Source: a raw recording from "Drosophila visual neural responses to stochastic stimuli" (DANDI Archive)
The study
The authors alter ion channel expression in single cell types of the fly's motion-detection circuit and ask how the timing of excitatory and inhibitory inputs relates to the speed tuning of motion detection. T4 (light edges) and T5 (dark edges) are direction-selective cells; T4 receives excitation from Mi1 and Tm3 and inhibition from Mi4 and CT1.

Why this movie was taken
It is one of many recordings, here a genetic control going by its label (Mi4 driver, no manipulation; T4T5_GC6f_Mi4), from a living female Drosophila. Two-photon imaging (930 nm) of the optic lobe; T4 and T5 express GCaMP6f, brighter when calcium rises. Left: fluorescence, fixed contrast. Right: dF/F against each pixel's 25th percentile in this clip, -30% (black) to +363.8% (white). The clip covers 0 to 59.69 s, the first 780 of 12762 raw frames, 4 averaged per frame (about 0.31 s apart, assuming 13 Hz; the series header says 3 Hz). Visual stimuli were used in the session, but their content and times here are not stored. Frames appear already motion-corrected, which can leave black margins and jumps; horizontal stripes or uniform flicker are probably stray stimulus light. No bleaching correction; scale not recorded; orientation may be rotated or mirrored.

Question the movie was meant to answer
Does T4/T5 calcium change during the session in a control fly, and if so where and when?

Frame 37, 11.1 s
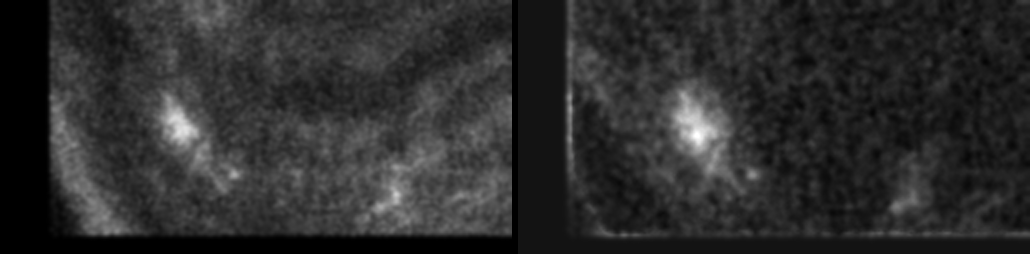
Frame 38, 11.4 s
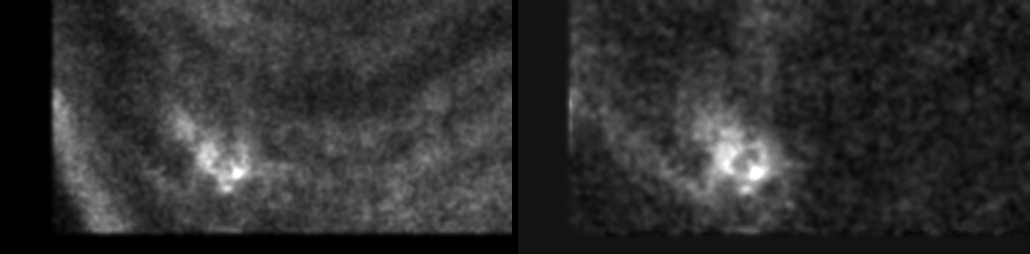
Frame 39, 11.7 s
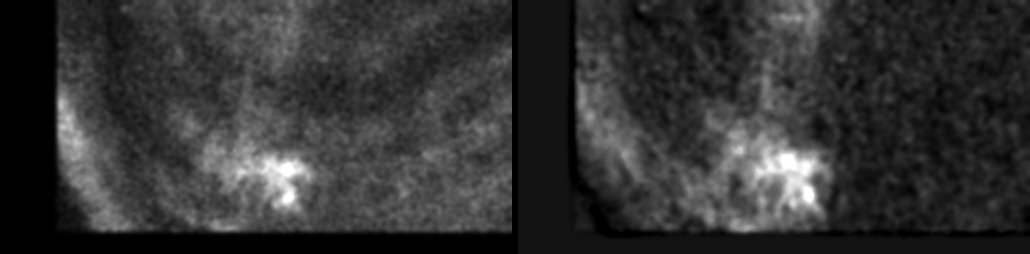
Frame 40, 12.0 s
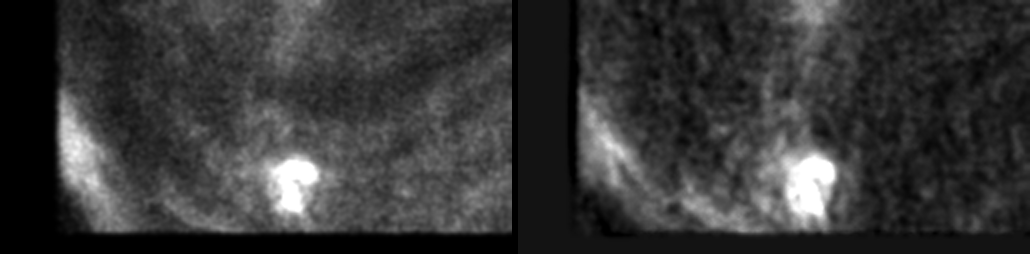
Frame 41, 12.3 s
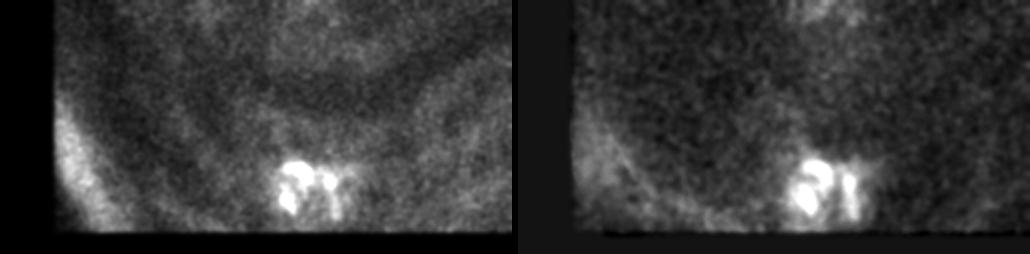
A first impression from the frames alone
The crescent and the far band behave like two visible ends of one arc swept by the same wave, reversing with direction. Seen: in bout one the crescent responds from about 11.4 s, its last end peaks near 12.6 s, and the far band is still faintly raised at 13.5 s. In bout three the order flips: the far band rises first (33.2 to 33.8 s), then the near end of the crescent, then its opposite end by 35.7 s. Both curve as if they joined below the imaged area, and neither shows a clear response in the darkening bouts. Inference: this could be one input layer, possibly the medulla layer of T4 dendrites, seen twice as it leaves and re-enters the plane. The notes treated the two bands separately.

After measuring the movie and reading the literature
Two glowing bands, probably not one swept arc
In one fly's motion-vision centre, activity swept along a bright edge in opposite directions in two episodes, while a thin band on the far side lit up in the same two episodes but with timing that does not fit a single steady wave crossing both.

Tests first. The decisive ones, a z-stack, a larger field, a T4-only label and a stimulus log, cannot be run here, so which tissue each band is, and which bouts were brightening, stay untested. The claim rests on one fly and two informative bouts of five.

The first reader proposed that the left crescent and the far-right band are two ends of one arc, perhaps the medulla layer of T4 dendrites, crossed by one wave that reverses. Much of the description is right. Both bands respond in bouts 1 and 3 and not in 2 and 4, and their peaks swap order. The crescent truly sweeps, top to bottom then bottom to top, at 20 to 22 pixels per frame. The far band is a real, stationary ridge at z 9 and 11, against a quiet maximum of 3.2.

The single steady wave fits less well. In 2 of 2 bouts the lag is too short (about 1 and 2 frames against 8 to 9 predicted) and the far band stays active two to four times longer than the crescent. Its internal order fits the wave in bout 1 but not in bout 3, where it should have reversed; this comparison was not flank-subtracted, and the subtracted version was inconclusive. The crescent and the far band share no good circle. A thin line just inside the crescent, lit at once along its length, fits the far band better, but tissue beside it also responds, so that line is contaminated.

Other movies do not settle it. Two of five show similar anatomy, both with Mi4 silenced. In one, the far lines follow rather than lead a crescent sweep like that of bout 3. In the other they stay low during large crescent responses but join it in two events.

Could processing make this? Four-frame averaging makes sub-frame delays fragile, though not lags of 8 frames. One optical plane cannot show whether bands join below it. The clip is 780 of 12,762 raw frames, so more bouts exist unseen. The moving margin and up to 2 pixels of residual motion were corrected; background may supply up to half of the far band's bout 1 mean, but not its flank-subtracted ridge.

My preferred reading, at about even odds, is a retinotopic crescent plus fibres near the second optic chiasm. The nearest paper opened, an EM study of that chiasm (PMC6797552), shows T4 bundles and T5 sheets there but no activity. A separate neuropil layer remains a serious rival. The source paper could not be opened. What is left as new is a timing mismatch in one fly, of low interest until the anatomy is known.

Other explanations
(1) Separate neuropil layer with its own retinotopy (edge of Lo1 or lobula plate): about 30%. For: its own slow time course, a small internal delay, early rise at f35.5 during the neighbouring right-hand patch. Against: thin and line-like; internal delay does not reverse. (2) One M10 layer leaving and re-entering the field, crossed by one wave (first reader): about 12%. For: peak order flips 2 of 2; internal order fits in bout 1; both silent in bouts 2 and 4; thin line plus far band share a curve that would pass at about y 123, just below the imaged edge. Against: lag and duration 2 of 2, internal order in bout 3, poor shared curve with the crescent, later far lines in rec_15982740. Uneven magnification, or the far band seen obliquely, could rescue the lag. (3) Registration, focus or background: about 5% as the whole cause. For: f1-3 rise, -0.39 shift correlation, bout 1 background. Against: shift explains 8% of quiet variance; ridge survives flank subtraction and stays in place. About 3% other.

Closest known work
Nearest: PMC6797552 (opened by passages), EM of the second optic chiasm: T4 fibres in bundles, T5 fibres in sheets between neuropils. Same cells and region; anatomy only, no activity. PMC5582866 (opened by passages): T4/T5 calcium imaging; calls the optic lobe neuropils columnar and retinotopic, which makes a sweep along a layer expected, but the passages show no such sweep or far band. PMC6338461 (opened by passages): T4 dendrites in M10, T5 in Lo1, axons to four lobula plate strata. PMC5047565 (opened by passages): lobula plate topographic map of T4/T5 terminals. PMC8371135 (opened by passages): T5 inputs. Left as new: only the timing mismatch between crescent and far band in one fly, with unproven anatomy.

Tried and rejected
Phase correlation failed on the software version; replaced by normalised cross-correlation. A whole-field activity threshold found only f39-43 and missed visible bout 3, and the top-1% screen missed visible events in rec_15982320; neither is used as negative evidence. Flank-subtracted far-band timing was inconclusive in bout 1 and crashed in bout 3 and was not repeated; the two-half lag is not flank-subtracted. A circle through the far band alone is degenerate (nearly straight). Not runnable: z-stack, larger field, T4-only driver, stimulus log.

